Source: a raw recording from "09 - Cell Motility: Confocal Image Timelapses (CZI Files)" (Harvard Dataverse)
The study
Live cells with a constitutive red reporter were imaged hourly in hydrogels (3D culture inferred). Species, cell type and gel composition are not stated. Conditions are Control, Stiff and CondMed (inferred: untreated, gel stiffening, conditioned medium), each with three gels and three fields per gel, in four sessions.

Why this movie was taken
It is one recording of a collection made to track cell motility; it was not chosen for what it shows. This is CondMed, gel 1, field 1, last session. Left (grey): red reporter, maximum projection of 27 planes (nominal step 5.67 µm). Right: the same signal in red over middle-plane brightfield, which the authors used to track gel drift. 10 frames, 1 h apart, labelled 65-74 h (possibly up to 1 h earlier); hour 0, treatment timing and dose are unknown. Field 639 µm, 1.07 µm/pixel, 10x/0.30. Contrast is fixed within the movie; the brightest parts saturate. Drift is uncorrected: shared motion is gel or stage drift, and cells can brighten or fade by changing depth. Lack of red does not mean lack of reporter. Large round brightfield outlines are unidentified.

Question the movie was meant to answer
Do the reporter-carrying cells change position or shape over these hours, apart from motion shared by the whole field?

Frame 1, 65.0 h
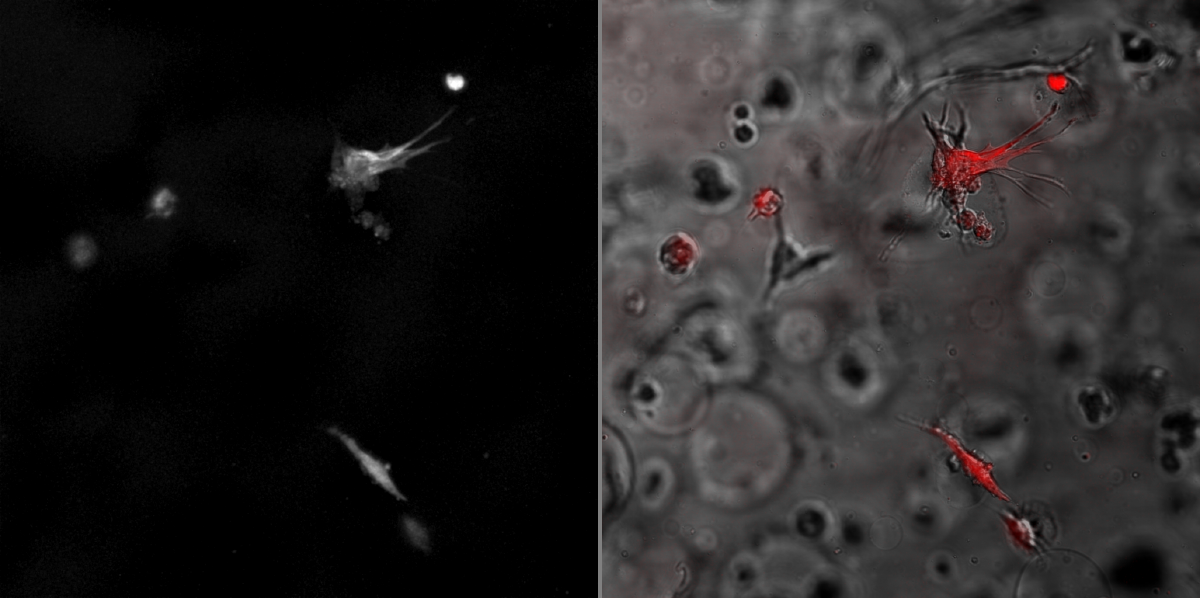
Single cells and one larger multicellular-looking body sit in a hydrogel, probably in 3D, carrying a constitutive red reporter that shows where a cell lies but not what it is signalling. In other 3D matrices, a cell elongates by pushing out actin-rich protrusions, gripping adhesive sites and pulling with actomyosin, while it squeezes through the mesh or degrades it. Conditioned medium could alter this through secreted factors. The hourly frames test whether cells travel or only remodel their arms, once shared gel drift is discounted.

By 65 h the cells are in very different mechanical states. The irregular body sends a fan of long, straight processes to one side and shorter, reporter-poor prongs to another, while rounded, granular lobes hang from its far end; this suggests strong traction in several directions, though the lobes could be attached neighbours or dying cells. A spindle cell is polarised along one axis, its end close to a second labelled cell. Two others stay round. One of them has a spiky rim and a single short forked protrusion, about 15 µm long, with a much finer thread running on beyond its tip, so it probably holds the gel on that side; the other shows no visible grip. The compact, saturated cell near the fan may be rounded for division or death. Branched and elongated cells show no visible red, either because they lack the reporter or because they lie outside the depth that records it. One frame cannot reveal movement.

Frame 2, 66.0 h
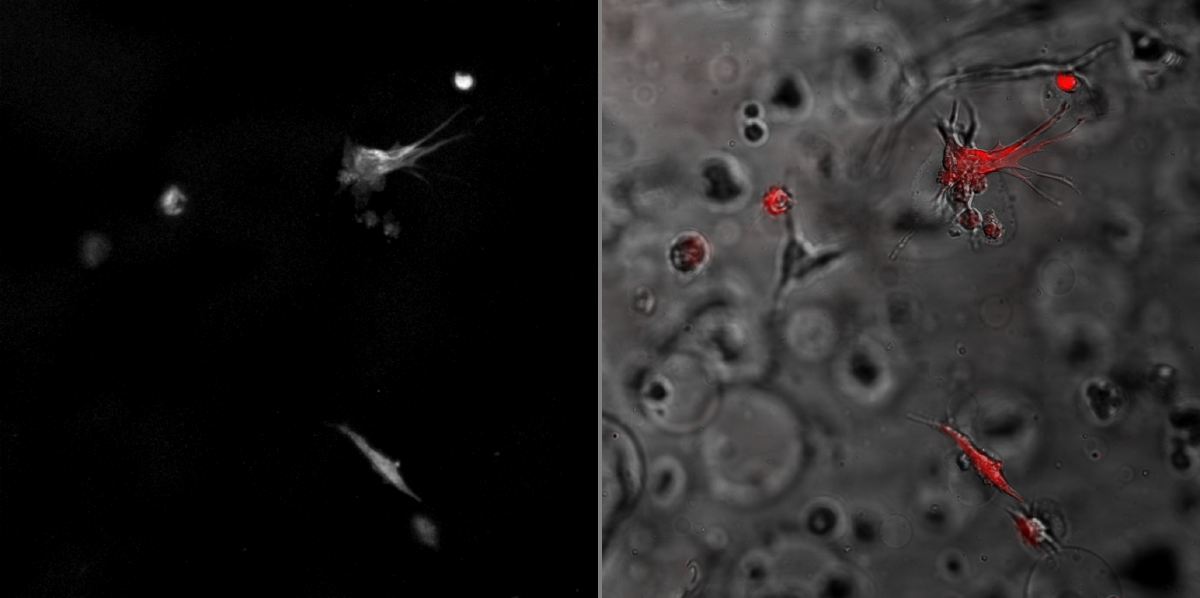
The cells mostly hold their places while some of them rework their grip on the gel. Nearly all labelled and unlabelled cells shift together by about 11 µm, so this is gel or stage drift, not migration. The clearest cell-driven change is in the spiky round cell. Its short forked protrusion is no longer seen beside the body, and only the fine thread that already ran ahead of its tip remains along the same line. The thread is probably a retraction fibre, or the thinned end of the process itself, still stuck to the matrix. Failed adhesion near the body, or contraction outpacing actin-driven extension, could explain the withdrawal, although a small focus change could also hide the fork; the brighter reporter may reflect rounding or a change in depth.

The fan-shaped body keeps its long processes, which suggests they are stably anchored. The granular lobes at its far end spread slightly apart, with a more distinct neck to the body, fitting either cells detaching or fragments being shed. The spindle cell stays polarised without advancing. The compact, saturated cell has neither divided nor respread, which weakens the division reading but does not exclude it.

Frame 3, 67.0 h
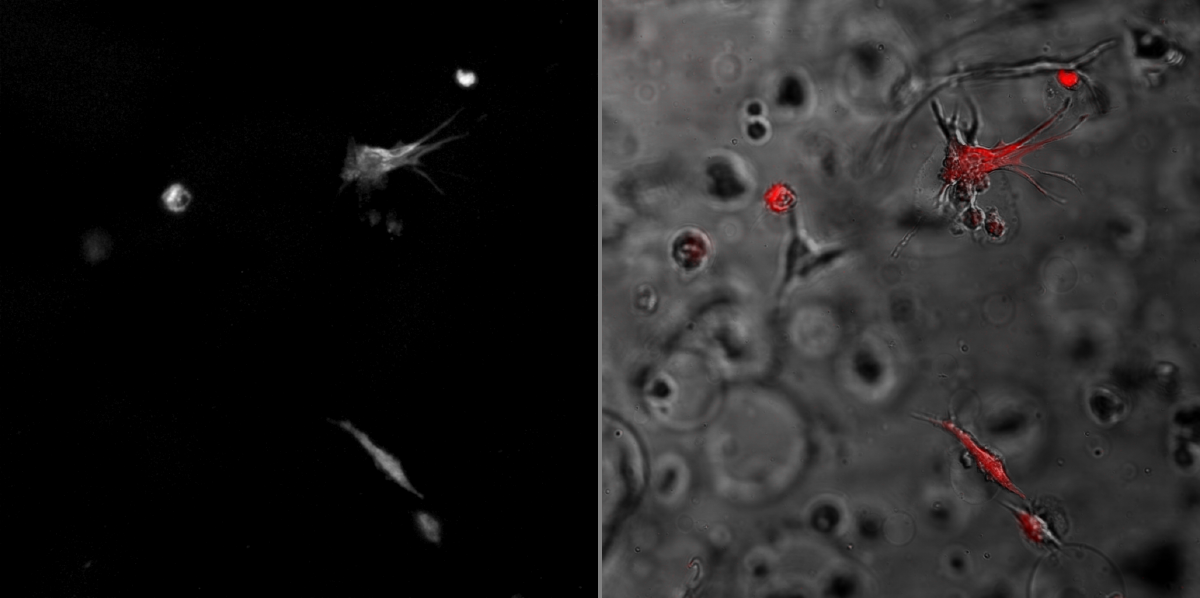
The cells remain anchored rather than migrating: labelled and unlabelled cells again shift together, by only about 5 µm, and none clearly outpaces that drift. The spiky cell stays round, with short spikes around its rim and the same fine thread trailing into the gel. An hour without respreading suggests stable rounding rather than a brief step between protrusions. The persistent thread supports a retraction fibre still bound to the matrix. Its reporter brightens into a fuller ring, which could reflect rounding or a change in depth.

The spindle cell keeps its axis and its thin leading or trailing process, while a small bulge on its flank flattens, probably local cortical remodelling. Its neighbour looks more tapered toward it, so the two may be in contact, although a depth change could also sharpen that outline. The fan-shaped body retains its processes, and its granular lobes remain attached without separating further, so detachment is not progressing visibly. The compact, saturated cell still shows no division.

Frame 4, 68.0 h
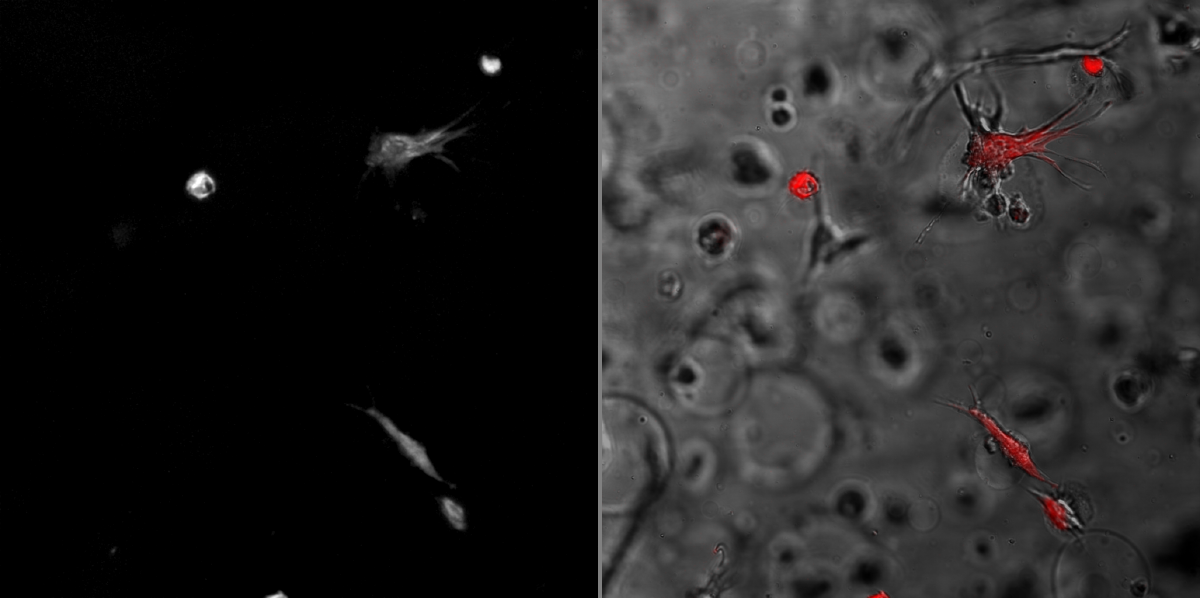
The cells are still anchored, and the change that most looks cell-driven is at the far end of the spindle cell, which seems to be probing the gel in a second direction. There, beside the existing long process, a side prong that was a short stub with a blurred, pale continuation becomes a sharp arm about 20 µm long that carries reporter, so the tip is forked. Actin-driven branching at the end away from its neighbour would explain it, as in other 3D matrices where cells test several adhesive sites before committing to one. The whole fork sharpens at the same time, however, so part of this arm was probably present already and has come into focus. The cell body does not advance along either branch.

Labelled and unlabelled cells alike move about 30 µm together, the largest gel or stage drift so far, which also brings a bright labelled cell to the field's edge. The reporter fades in the granular lobes and in a distant round cell together, favouring a depth change over dying lobes losing reporter. The lobes stay attached, and the spiky cell remains round and brighter, its thread still reaching the same spot in the gel.

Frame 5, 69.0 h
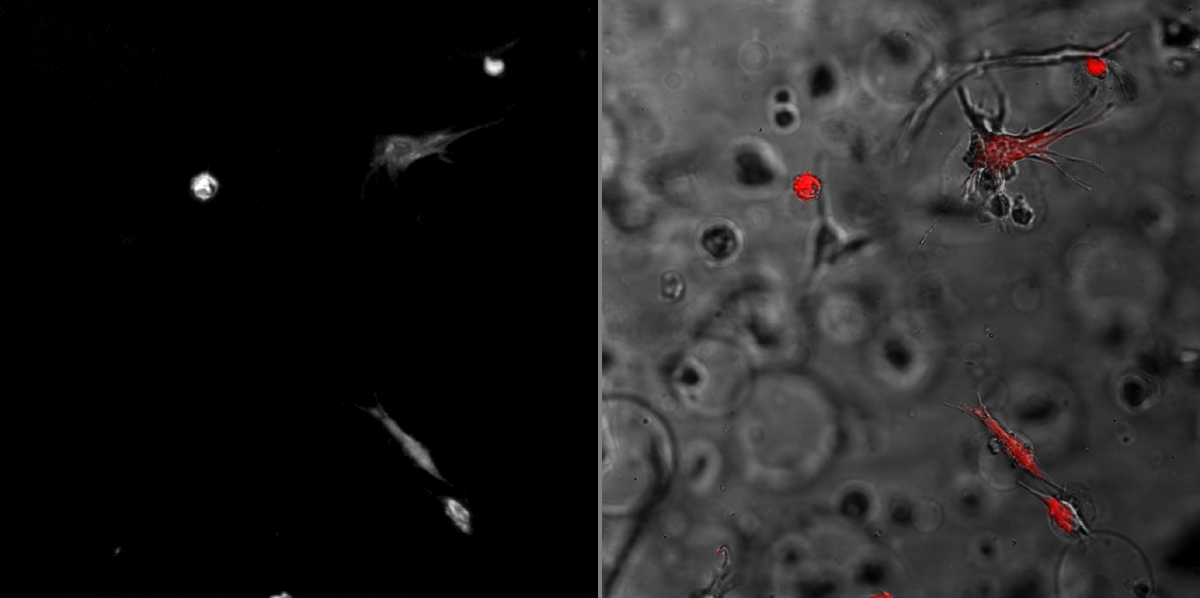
The cells keep their positions but keep testing the gel with fine processes, and the spindle cell's probing has not led to an advance. Its prong and its longer process at the forked end both shorten by about 5 µm, while its body moves only with the roughly 4 µm shift shared by the field. Weak adhesion could let actomyosin pull both arms back, although a focus change could hide their tips. Its neighbour's thin process alongside the spindle's near end is now sharp for about 40 µm. A blurred process already lay there in earlier frames, so much of this is the neighbour coming into focus; some growth is possible.

The round cell shows more short spikes, including one on a new side, so it is probing elsewhere without polarising. Its old thread is thinner but still straight and still ends at the same place in the gel, about 30 µm out, which suggests the distant attachment is holding.

In the fan-shaped body, the reporter now marks one long process more than the others, yet the brightfield processes persist, so retraction is unlikely. Reporter is nearly gone from the lobes and the distant round cell, whose outlines remain intact, again favouring a depth shift over lysis.

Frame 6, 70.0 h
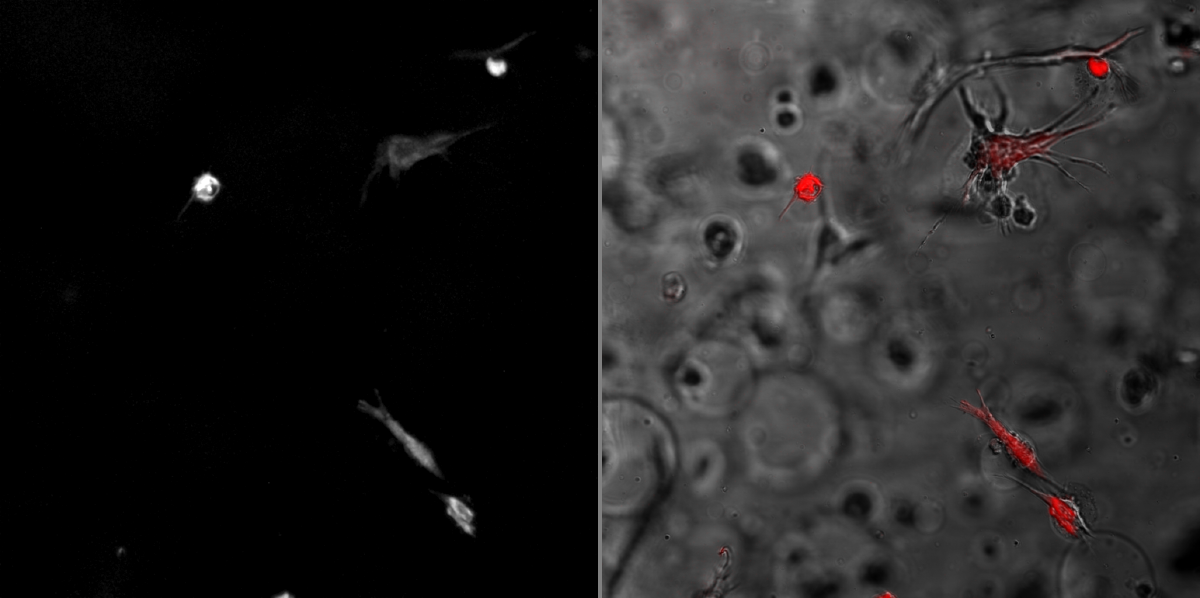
The round, spiky cell is breaking its symmetry by filling out its old line of attachment. A straight, reporter-filled process about 30 µm long now lies where the fine thread ran an hour ago, on the same line and ending within 2-3 µm of the same spot in the gel. The body keeps its place apart from a roughly 2 µm shift shared with its neighbours, so this is remodelling without migration. The likely reading is that actin and cytoplasm moved back out along a fibre whose tip had stayed bound; in other cells, those rounded for division respread along their retraction fibres (PMC7614879). A slim process coming into focus is the main alternative. One process does not yet make the cell polarised for travel.

The spindle cell's two arms behave differently: the side prong lengthens by about 4 µm, while the longer arm draws back several micrometres more and its end frays into finer branches; the body stays put. Beside it, the neighbour's thin process can now be followed for about 70 µm, nearly twice as far as an hour earlier, through growth, sharper focus or both. Faint reporter now marks the long cell beside the compact saturated one, so that cell does carry it. A small granular cell also gains a trace of signal, which suggests a focus or depth change rather than new expression.

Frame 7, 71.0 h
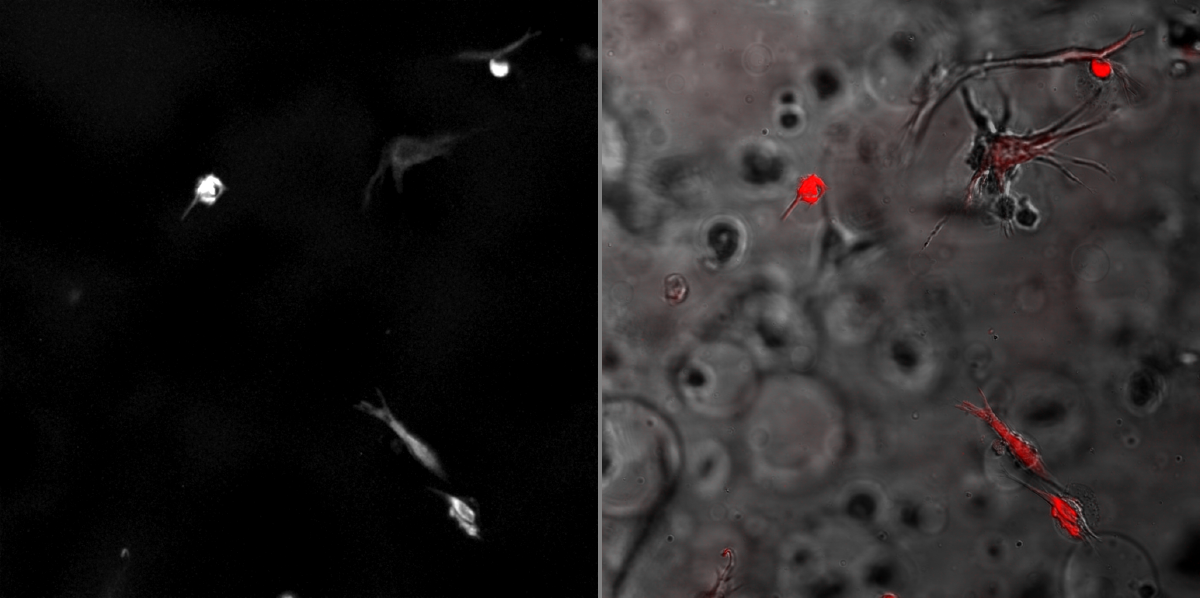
The spiky round cell keeps its process for a full hour, which supports a filled arm holding in the gel rather than a brief probe. The process stays about 30 µm long and straight, with its tip fixed in the gel, but looks roughly twice as wide, with edges now visible in brightfield. More cytoplasm probably moved in along the old fibre's track, behind an actin core and perhaps with microtubules stabilising it, although a change of focus could widen it too. The body has not elongated or been drawn clearly toward the tip, moving with the 3-4 µm shift shared by its neighbours, so any traction is too weak, or the surrounding mesh too confining, to displace it.

The spindle cell keeps both forked arms without advancing. The fan-shaped body loses reporter from its long process, which is still present in brightfield but blurring, whereas the long cell beside the compact one and the small granular cell brighten as their outlines sharpen. These opposite changes favour a depth or focus shift over altered expression; the raised background haze across the field is a separate imaging change.

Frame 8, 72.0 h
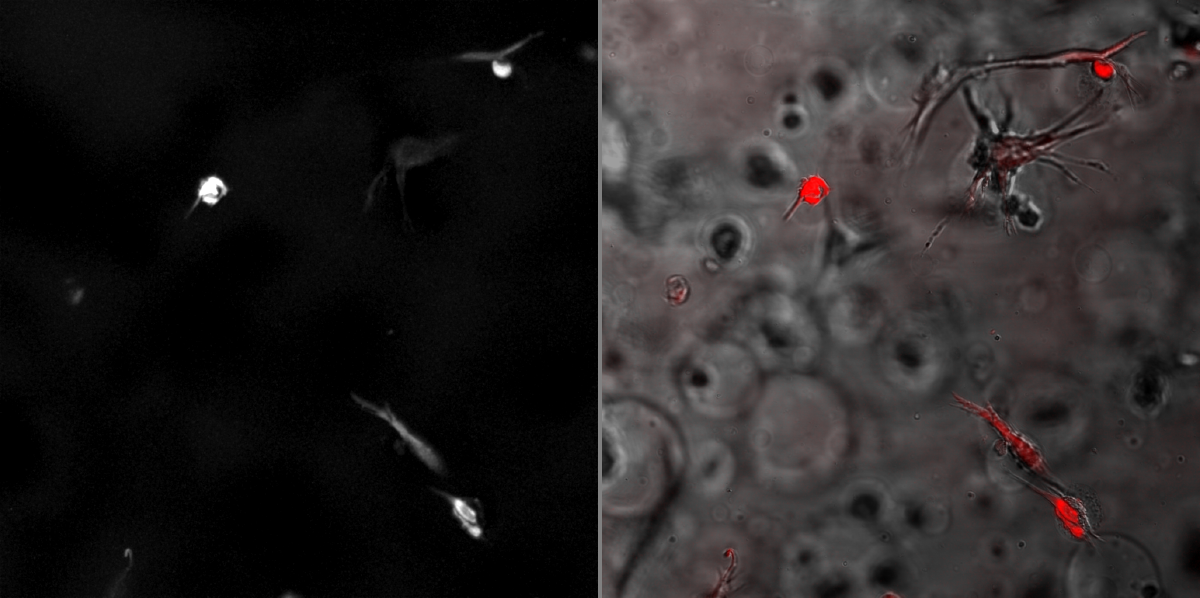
The spindle cell appears to favour one direction at its forked end. The longer arm, now clearly made of two slender branches, reaches roughly 10 µm further into the gel, beyond the 2-3 µm shift shared by the field, while the side prong drops from about 24 µm to a stub of about 10 µm at its base. Actin growth in the better-anchored arm with retraction of the other would explain this, though a focus change could hide the outer part of the prong. The body does not follow, so this is still exploration without travel.

The spiky cell keeps its process for a second hour at nearly the same length. Reporter in it dims while its brightfield edges stay clear, so the process has not been withdrawn; it is holding without visibly pulling the body forward.

In the fan-shaped body, reporter now marks a slender process running toward the granular lobes. It could be a new extension, but other cells' reporter also changes with depth, and the lobes partly obscure that area. The compact cell remains undivided.

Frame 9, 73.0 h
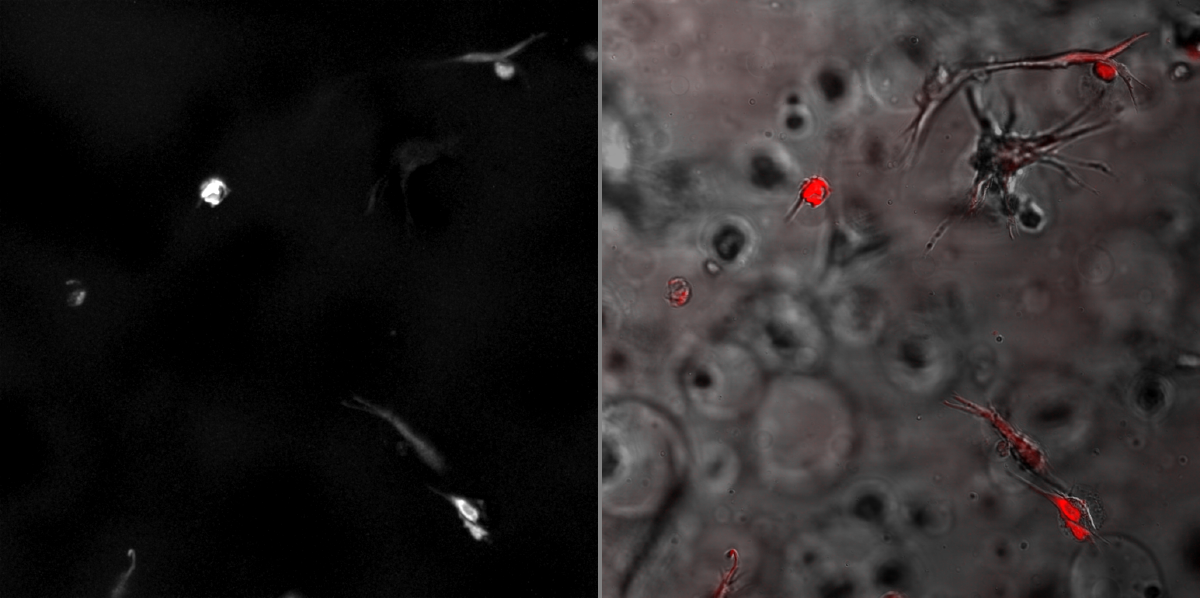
The spindle cell is still reworking its leading contacts without travelling. Its favoured arm ends in two slender branches: the outer one reaches about 9 µm further into the gel, beyond the 3 µm shift shared by the field, while the other gains only 2-3 µm. The side prong remains a short stub, which supports the cell having shifted its probing to this one arm, although the stub's outer part could still be out of focus. The body does not follow. Actin-driven probing without enough traction, or with a mesh too tight for the nucleus and body, would produce this.

The spiky cell keeps its straight process for a third hour at similar length. Its reporter has nearly gone from the outer part while the brightfield edges remain, so the process persists, probably leaving the best-imaged depth or thinning its cytoplasm.

The compact cell and fan-shaped body dim while the small granular cell brightens. The fan's brightfield outline is blurring and the granular cell's is sharp, so depth or focus shifts explain this better than lysis or altered expression. The compact cell remains undivided.

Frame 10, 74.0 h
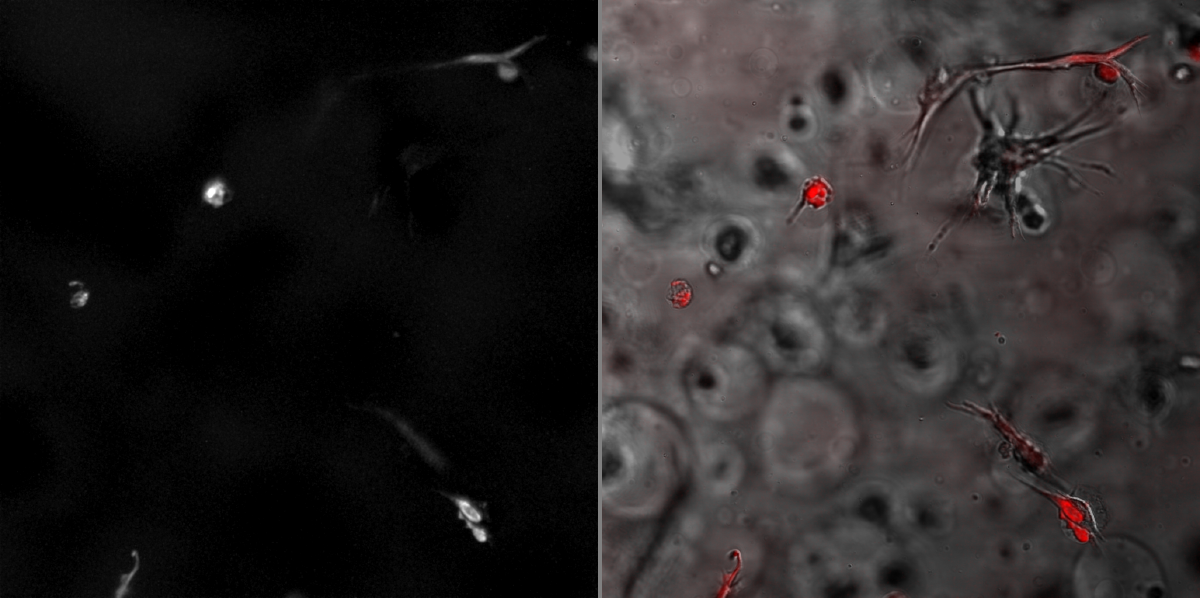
The cells end the recording still anchored: any body movement over this hour matches the roughly 3 µm shift shared by labelled and unlabelled neighbours. The spiky cell keeps its process for a fourth hour at nearly the same length, which suggests a stable contact or a mesh that confines it, without enough pull to move the body. Its reporter dims, and small dark rounded structures now stand out around its rim. These could be membrane blebs from cortical contraction or reporter-excluding vacuoles, although lower saturation and a new focal level could simply reveal them.

The spindle cell keeps one branch of its forked end in place while the other ends about 10 µm short of where it reached an hour ago, through retraction or loss of focus as the cell blurs. Its reporter fades there while both branches persist in brightfield, and reporter appears further along the long cell beside the compact one, again fitting depth changes. The neighbour's reporter lies in two lobes parted by a dark line, the end lobe smooth and round in brightfield; this could be one indented cell or two touching cells, and no division was seen. The compact cell has not visibly divided.

Across nine hours, these cells extend, withdraw and hold processes but show no convincing travel. This field alone cannot show whether conditioned medium plays any part.

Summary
The cells sit in a hydrogel, probably in 3D, and extend actin-rich processes to test for adhesion; travel would need traction and a mesh that lets the body through. Over nine hours they mostly remodelled processes. The spiky round cell lost sight of a forked protrusion by 66 h, but a fine thread on the same line stayed attached to one spot in the gel. At 70 h a reporter-filled process about 30 µm long occupied that track, ending within 2-3 µm of the thread's end, and it held through 74 h. This looks like refilling of an old line of attachment, as cells respread along retraction fibres elsewhere (PMC7614879), although focus contributes. The spindle cell's forked end changed repeatedly: a side prong was distinct from 68 to 71 h, then only a stub remained; the longer arm drew back by about 14 µm from 68 to 71 h and then reached out again, one branch by about 18 µm, by 73 h. It ends close to where it began, so the probing gained little net reach. Its neighbour's long process alongside sharpened from a blur at 65 h, so its growth is uncertain. The fan-shaped body kept most of its processes, probably anchored. No cell visibly divided. Actin and adhesion were not labelled, so these mechanisms are inferred.

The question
Partly answered. Shape changes are likely at the spindle's fork from 68 to 73 h and in the spiky cell, whose thread becomes a thick process between 69 and 71 h. The neighbour's apparent elongation is not secure, because it came into focus at the same time. Travel is not convincing. From 65 to 74 h, labelled and unlabelled cells shift together by roughly 55-60 µm, with the largest step, about 30 µm, at 67-68 h. Labelled bodies depart from this shared path by no more than about 10 µm, and unlabelled features differ among themselves by as much, so uneven gel deformation or defocus explains it. Slower movement and movement in depth remain untested. In two control fields from the same hours, labelled cells also held their places, mostly within 4 µm of the gel, so no motility effect of conditioned medium is apparent; three fields are too few to exclude one.

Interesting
The fan-shaped body loses nearly all its reporter by 74 h, and its main long process blurs in brightfield over the same hours, losing over half its fine contrast. Meanwhile a granular cell and the long cell gain reporter as they sharpen. A slow depth shift is the simplest cause, with cells leaving and entering the recorded depth. It is not the whole proof: the body's reporter was already down by almost half at 69 h, when its brightfield was sharpest, and a projection through many planes should tolerate small shifts. An offset between the two images, or some bleaching or reporter loss, remains open. Confidence is high for the fading, moderate for depth. Individual planes, beads and a viability dye would test it.

The spiky cell keeps one attachment point throughout and holds a full process for four hours without its body clearly following. This could mean weak contractility or a confining mesh; confidence is moderate for persistence, low for cause. Traction microscopy, myosin inhibition and a degradable gel would separate these.

The neighbour's process lies alongside the spindle cell, and by 73-74 h its reporter forms two lobes, one around a dark oval. The alignment could be contact guidance or chance; the oval could be a reporter-poor nucleus or a vacuole, and the lobes one indented cell or two touching cells. Confidence is low. Membrane and nuclear dyes, with many cell pairs compared, would help.

